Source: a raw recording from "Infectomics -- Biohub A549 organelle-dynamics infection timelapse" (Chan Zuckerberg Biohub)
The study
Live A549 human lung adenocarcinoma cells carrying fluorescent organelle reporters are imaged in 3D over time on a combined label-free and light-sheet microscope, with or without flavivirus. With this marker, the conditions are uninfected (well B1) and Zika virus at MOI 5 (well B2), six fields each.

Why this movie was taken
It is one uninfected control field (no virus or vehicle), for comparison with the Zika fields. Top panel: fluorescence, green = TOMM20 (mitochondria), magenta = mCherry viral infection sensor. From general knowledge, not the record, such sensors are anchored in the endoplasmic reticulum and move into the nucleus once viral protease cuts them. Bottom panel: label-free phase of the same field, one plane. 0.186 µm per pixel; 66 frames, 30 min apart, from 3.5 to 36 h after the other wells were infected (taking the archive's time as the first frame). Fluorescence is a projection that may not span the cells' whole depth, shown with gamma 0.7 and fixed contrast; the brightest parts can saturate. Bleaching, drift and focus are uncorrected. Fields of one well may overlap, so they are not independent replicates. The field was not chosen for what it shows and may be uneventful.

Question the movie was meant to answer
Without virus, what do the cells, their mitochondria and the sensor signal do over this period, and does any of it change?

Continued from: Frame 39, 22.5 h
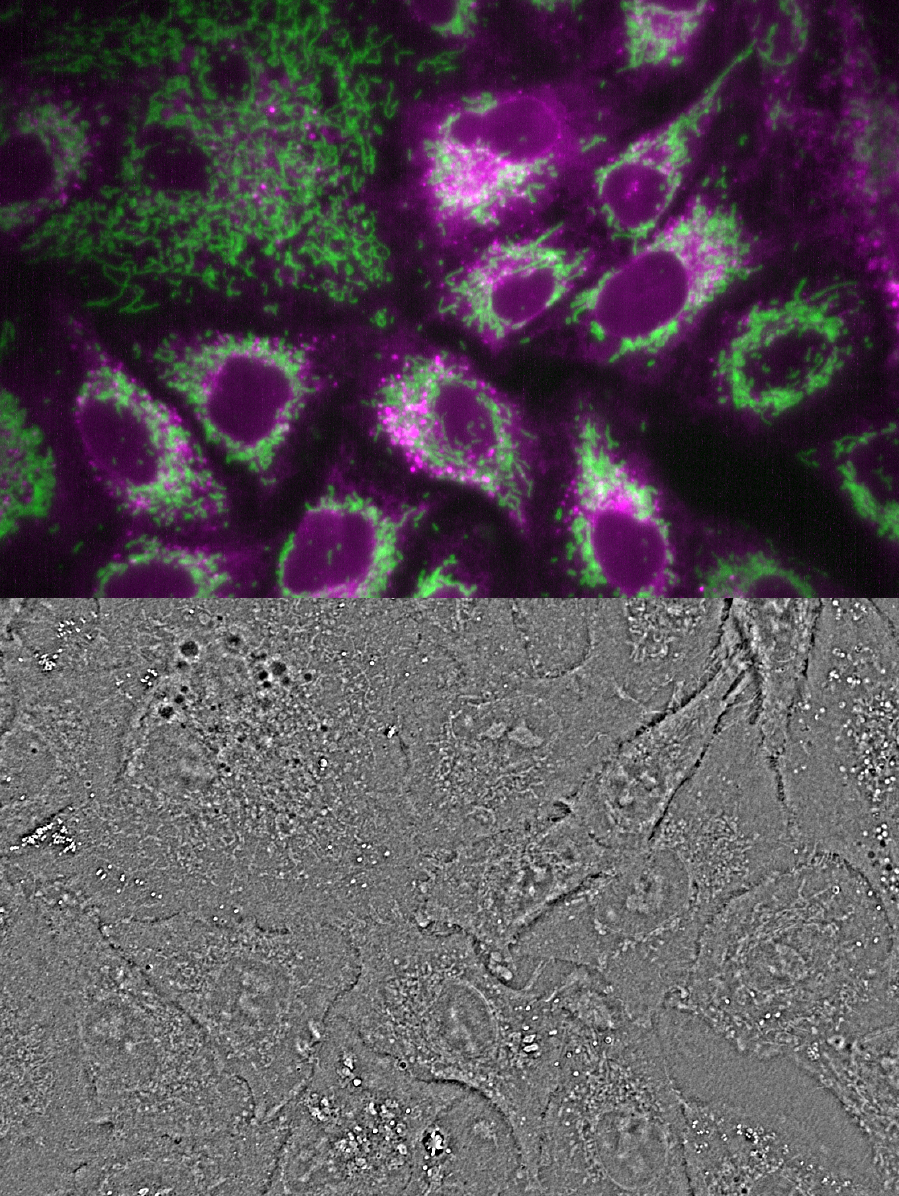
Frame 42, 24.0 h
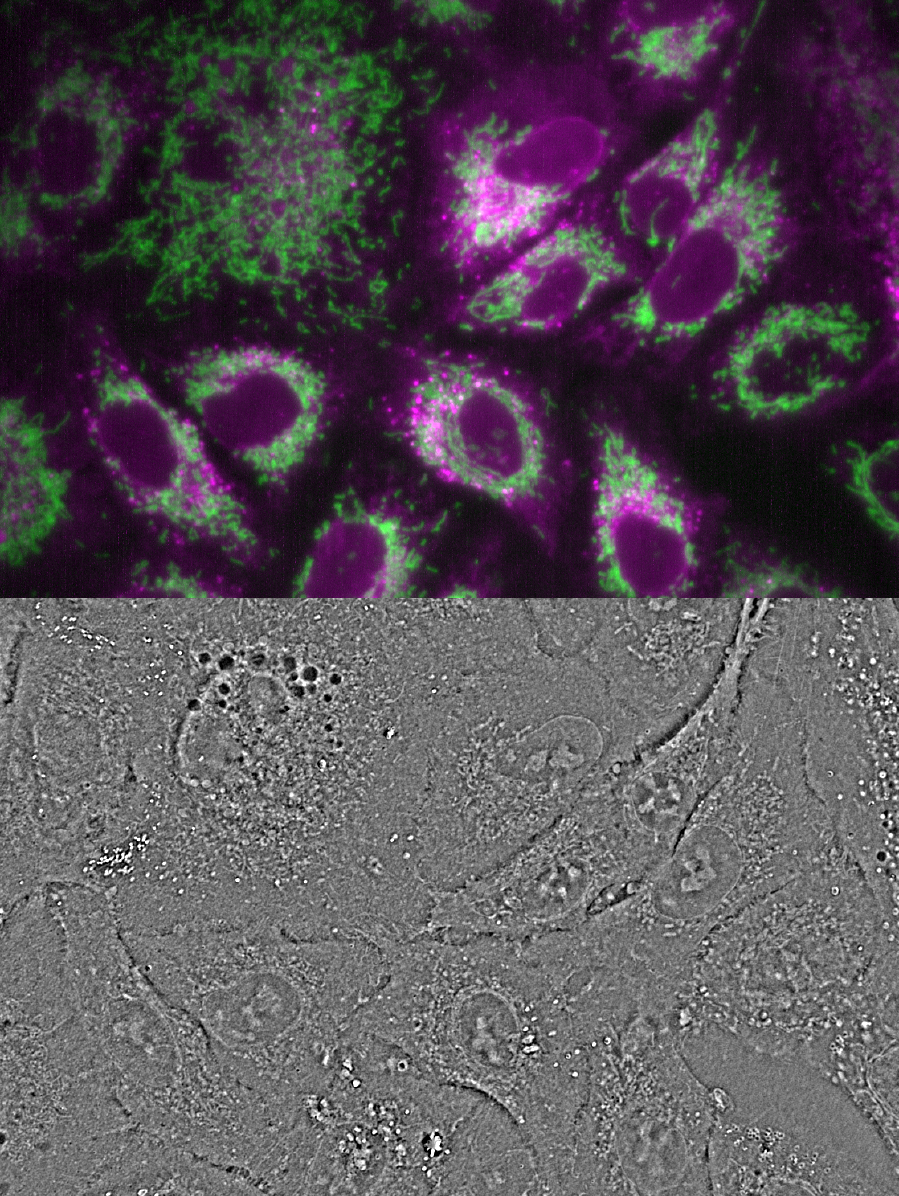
No cell divides in this interval; the small pair I take to be the 18.5 h daughters keeps remodelling. The upper one still has mitochondria running far along its tapered process at 23.5 h, but by 24.0 h most are back near the cell body, with filaments curving over the nucleus. Its process persists in phase as a narrow, thick-edged cable while the spiky cell's rear leaves the field, so a tensioned bridge or tail probably outlasts most of its organelle supply. Its sister elongates and extends looping mitochondria the opposite way.

The large vacuolated cell draws its mitochondria in from the left as that neighbour's nucleus moves toward it, more than shared field drift explains. Its curved central boundary returns with vacuoles along one side, probably renewed central thickening.

The bright daughter's nucleus now appears as one smooth oval, further favouring a transient lobe. Nuclear sensor and filamentous mitochondria persist.

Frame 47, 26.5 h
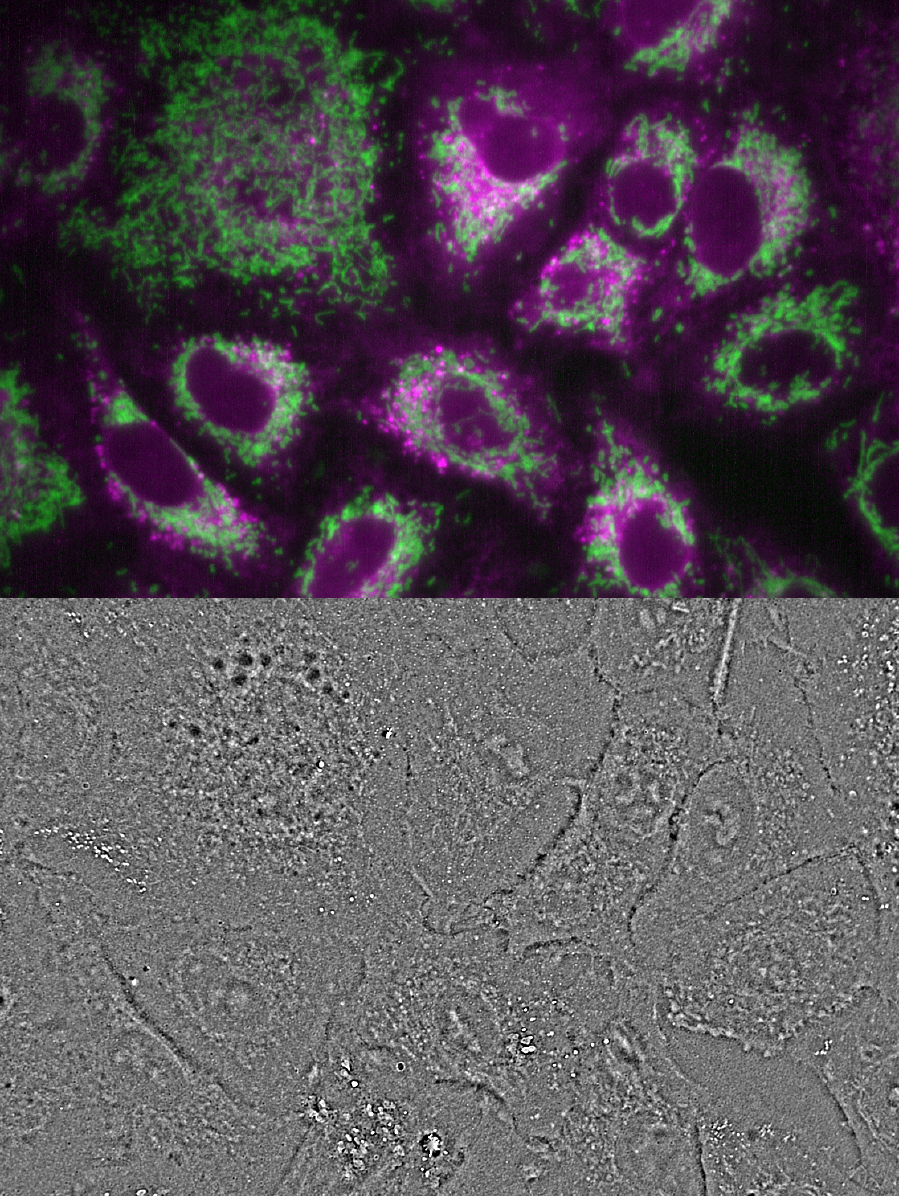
No cell divides in this interval; the small pair from the 18.5 h division gives up its stretched shape and spreads. Mitochondria briefly line the upper cell's process again at 24.5 h, so transport along it had not ended. By 25.0 h the cell has lost most of that process, leaving only a short strand at one corner, and its mitochondria curl around a rounder nucleus. The thick-looking edges of both cells thin by 26.0–26.5 h as they broaden, probably because tension along the old axis relaxed and new adhesions formed sideways. The lower cell's mitochondria close over its nucleus, though it stays flat.

The large vacuolated cell's curved boundary closes into a near-circle by 25.5 h, then fades, repeating the earlier reversible change, while mitochondria fill its two clear zones. The sensor-poor right-hand cell regrows a beaded margin facing the cell-free gap, probably renewed ruffling.

The bright daughter's nucleus becomes notched beside its puncta around 25.5 h, so its outline remains changeable. Nuclear sensor persists, but a late focus shift may make mitochondria over nuclei more visible.

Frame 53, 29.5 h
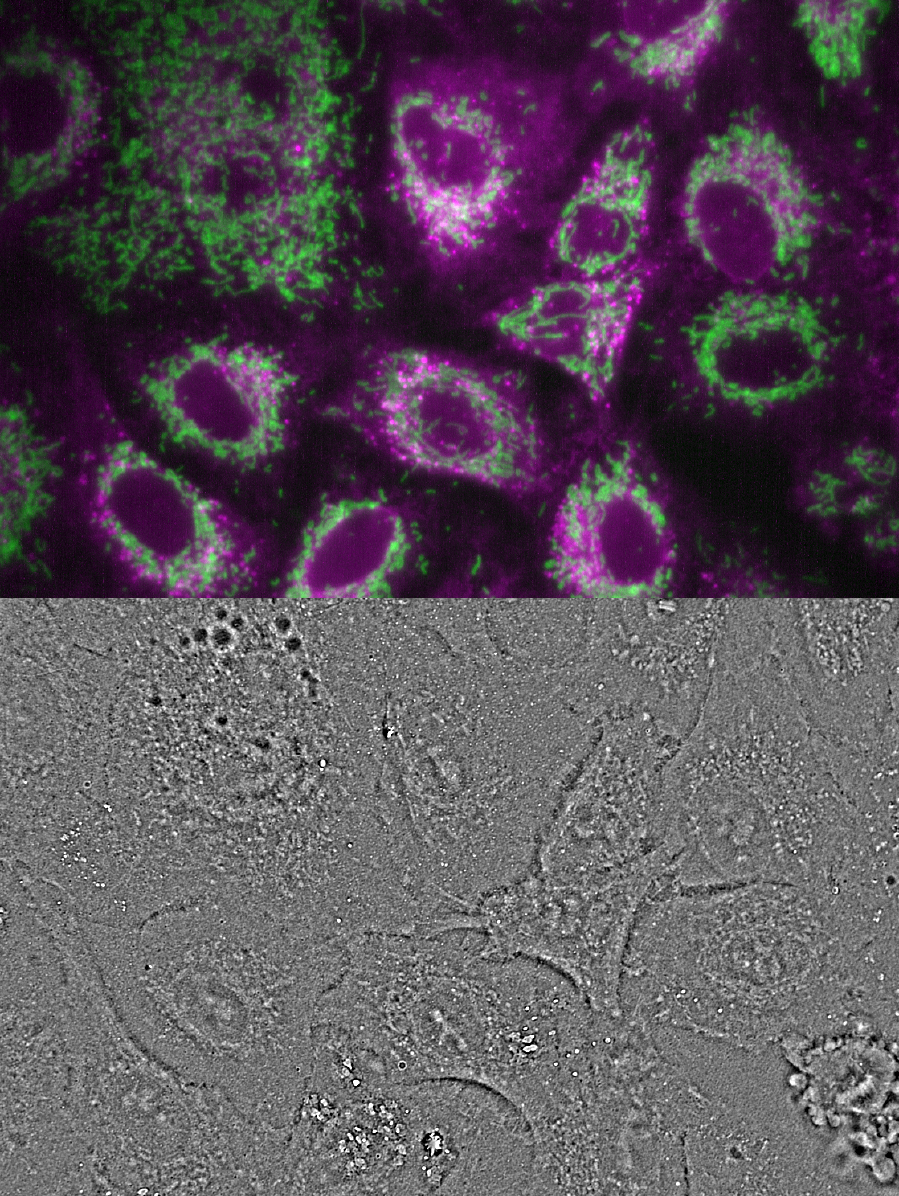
The cell at the lower right edge abruptly gives up its spread shape, probably to divide. It keeps long, straight mitochondria through 28.5 h and shows thick, angular edges by 29.0 h. By 29.5 h strong cortical contraction has made it heavily blebbing, with its mitochondria in short, separated clumps. Two blebbing bodies adjoin at the field edge, each with its own mitochondria. This favours late mitosis, since earlier dividing cells also rounded and beaded within an hour, but no chromosome plate is seen, so early death remains possible. Respreading would distinguish them. This is probably the sensor-poor cell's partner in the original compact pair, which has stayed along that edge since 8.0 h.

The small pair from the 18.5 h division becomes tensed again, reversing its sideways spreading. The upper cell tapers upward, and the lower becomes triangular with concave edges, its long mitochondria converging on one corner, probably along microtubules between anchored adhesions.

The sensor-poor cell loses its beaded margin from 27.0 h and closes its mitochondria into a neat ring. Two mitochondria-poor zones reappear in the large vacuolated cell, again favouring two nuclei or lobes. Nuclear sensor persists in other cells.

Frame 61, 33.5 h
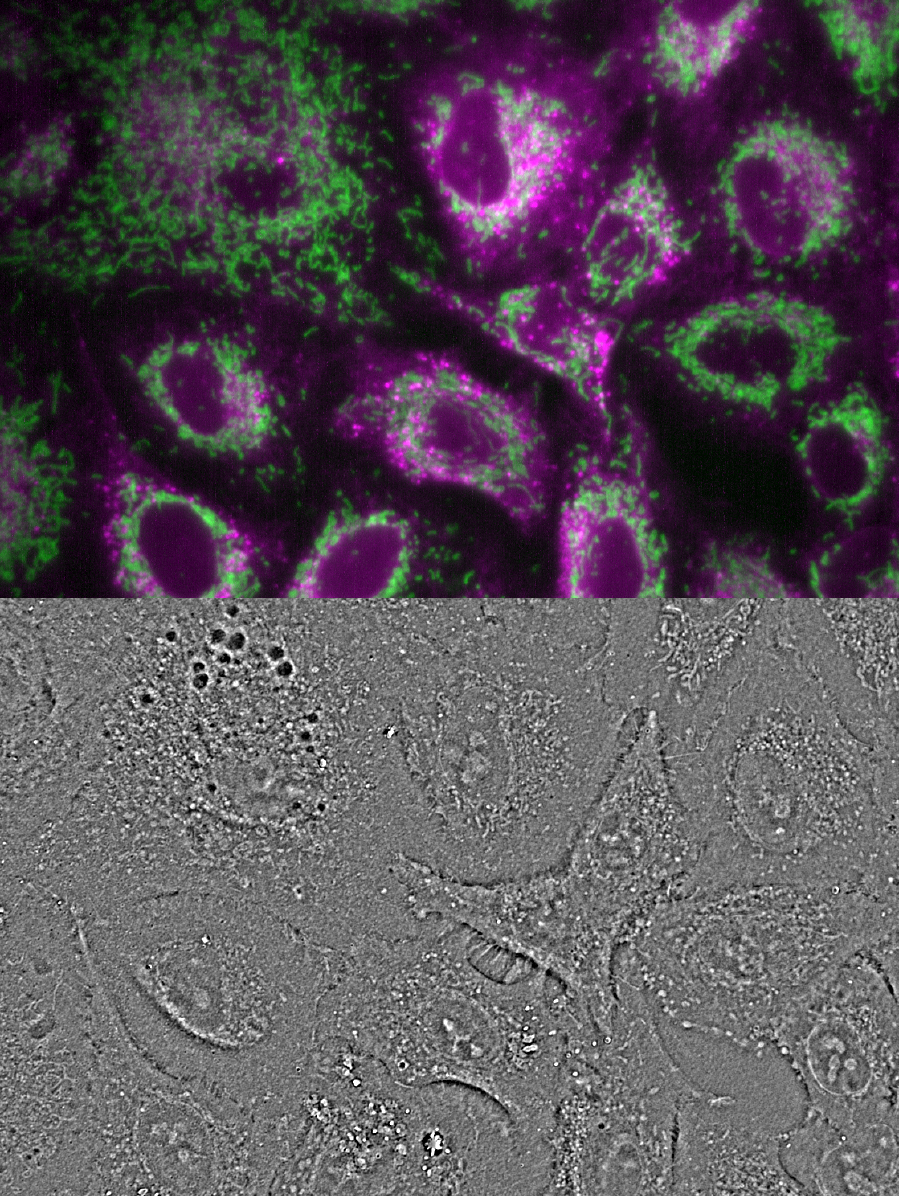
The lower-right cell survives and has almost certainly divided, so its blebbing was not early death. By 30.0 h two cells with matching beaded edges lie side by side at the corner. The upper has largely flattened, and by 31.0 h its mitochondria ring a compact nucleus with faint sensor signal; its probable sister, partly cut by the field edge, flattens below it. Nucleoli are distinct in the upper cell by 31.0 h and the beads shrink, a speed that fits mitotic exit.

The left-edge cell probably divides too. It has rounded by 31.0 h, is smaller and ruffled at 31.5 h, and has flattened by 32.0 h, with a small mitochondrial patch left at the edge.

The lower cell of the small pair keeps switching its protrusions. Mitochondria enter a process toward the upper right at 31.0–31.5 h, then a downward tail at 32.0 h, and finally extend about 25 µm on the opposite side, toward the large vacuolated cell. Comb-like fibres along its lower edge at 33.5 h are probably retraction fibres, so adhesions turn over while microtubules redirect organelles.

Elsewhere, nuclear sensor and filamentous mitochondria persist.

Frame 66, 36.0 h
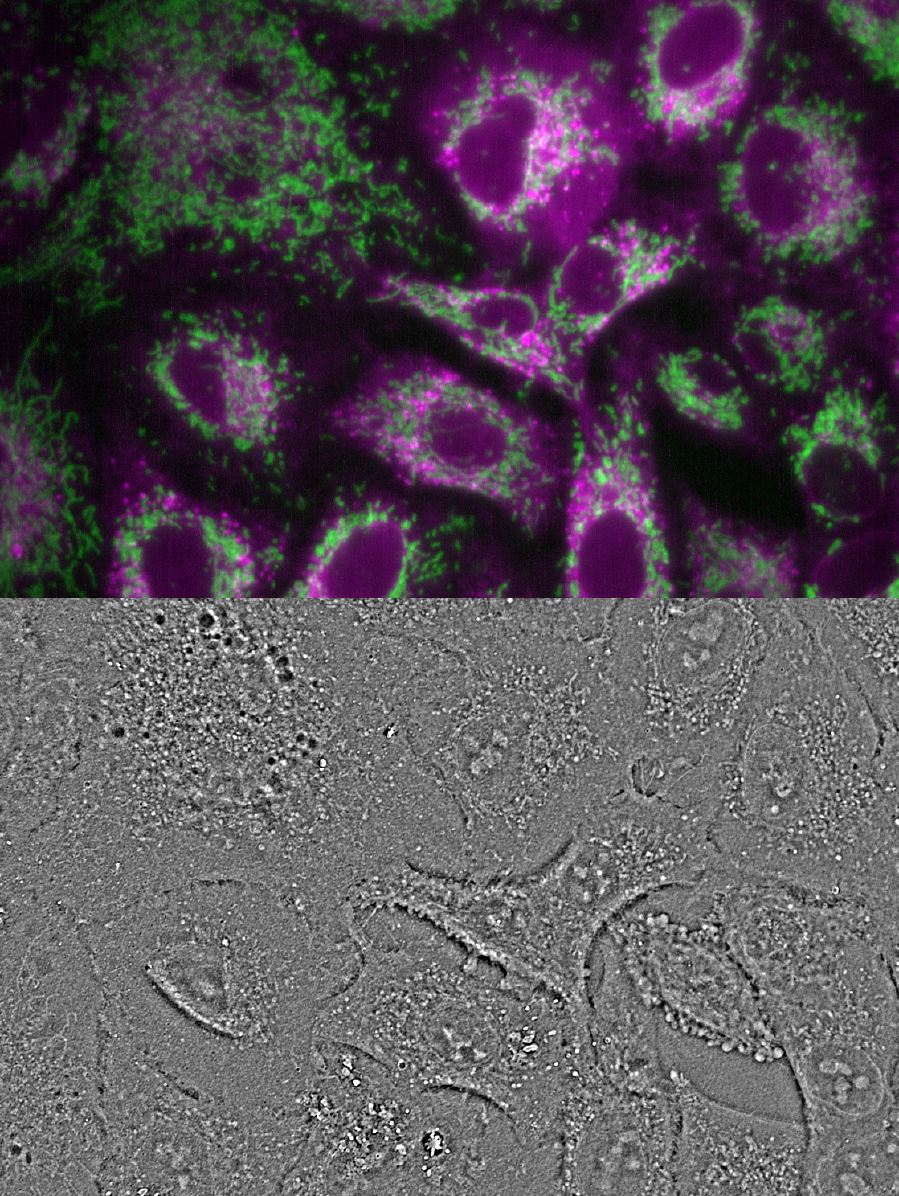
The sensor-poor right-hand cell divides, so its earlier neat mitochondrial ring was an interphase state that could still lead to mitosis. It is spread at 34.5 h, a contracted, blebbing body full of mitochondria at 35.0 h, and two daughters by 35.5 h. Both inherit mitochondria, but they respread unequally: by 36.0 h the upper is flat, while the lower remains elongated and beaded beside the cell-free gap. Local adhesion or cortical tension probably differs; beading alone does not suggest death.

The small neighbouring pair stays tensed but reorganises. The upper cell withdraws its upward taper and gathers mitochondria to one side, exposing its nuclear sensor; the lower loses its comb-like fibres by 34.0 h and disperses a dense puncta cluster.

The large cell's vacuoles look smaller by 36.0 h, though focus may contribute. Nuclear sensor persists to the end. Mitochondria are still largely tubular, but the brightest TOMM20 signal is about 30% lower than in the first hours and the segments look somewhat shorter. Bleaching, denser cells or mild fragmentation could explain this. The field therefore shows recurrent division and reversible remodelling, without a lasting, shared nuclear sensor shift or mitochondrial collapse.

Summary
Uninfected A549 cells kept growing, dividing and rearranging their organelles from 3.5 to 36.0 h. In interphase, mitochondria gathered around or beside the nucleus and repeatedly shifted between rings, caps and long bundles, probably through microtubule transport with fusion and fission. The mCherry sensor stayed in cytoplasmic puncta, probably lysosomes, and in a diffuse nuclear pool.

I count about nine divisions: two near 7.0–7.5 h, then at 11.0, 12.5 and 18.5 h, two near 19.0–19.5 h (one cut by the field edge), one near 30 h at the right edge and one at 35.5 h. Two more are probable at other edges, near 12.5 and 31–32 h. Dividing cells rounded, scattered their mitochondria and lost the distinct nuclear sensor pool; most followed daughters regained it within about an hour, as expected when the envelope re-forms and import resumes. Between divisions, cells migrated, pulled out tensed processes (22.5–24.5 h), retracted them and respread. No cell clearly died.

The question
The movie answers this partly. Without virus, cells stayed viable and proliferated, mitochondria rearranged reversibly, and nuclear sensor was present from the start and still present at 36.0 h; in the central spindle-shaped cell, followed from 9.5 to 29.5 h, it stayed about 2.4–4.6 times the peripheral cytoplasm without a steady trend. The clearest changes accompanied mitosis (6.5–8.0, 10.5–13.0, 17.5–19.5, 29.5–31.0, 35.0–36.0 h), so nuclear mCherry alone cannot indicate infection. In one Zika field, by contrast, several nuclei become far brighter than at the start by about 18–25 h and many cells later shrink or round up, so a rise above each cell's baseline is the useful sign.

Two slow drifts are shared with three other fields of this control well. The brightest TOMM20 signal falls (by about 30% here), and mitochondrial segments look modestly shorter late on; bleaching, crowding or mild fragmentation could contribute. Total sensor brightness also dips near 10.5 and 25.5 h and peaks near 20 h; similar rises and falls in the other control fields, and partly in the Zika field, make much of this probably acquisition rather than biology. Fields of one well are not independent, so small trends remain open.

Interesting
1. The sensor-poor cell that divides at 35.5 h comes from the compact pair, and the cell dividing near 30 h at the right edge is probably its partner. At 3.5 h one of the pair was flat and the other beaded, the beading was on the other cell by 8.0 h, and the 35.5 h daughters again show one flat and one beaded. The pair may therefore have been new sisters, implying cycles near 26 and 32 h and slow, unequal respreading beside the gap. Resemblance is clear, explanation uncertain. Test with earlier lineage tracking, a membrane–cortex linker reporter and patterned adhesion.

2. The large vacuolated cell never visibly divides and shows two mitochondria-poor zones from 3.5 h, while a curved boundary around its centre comes and goes. It may be binucleate or polyploid, perhaps senescent. Non-division is well supported within this window; the rest is tentative. Test with DNA and lamin labels, EdU, p21 and 3D phase.

3. Mitochondria radiate from clustered puncta in a new daughter at 18.5 h, and puncta often sit inside mitochondrial caps. Centrosomal asters may gather both organelles. I am moderately confident of the pattern, less of the cause. Test with centrosome, tubulin and LAMP1 markers plus brief nocodazole.

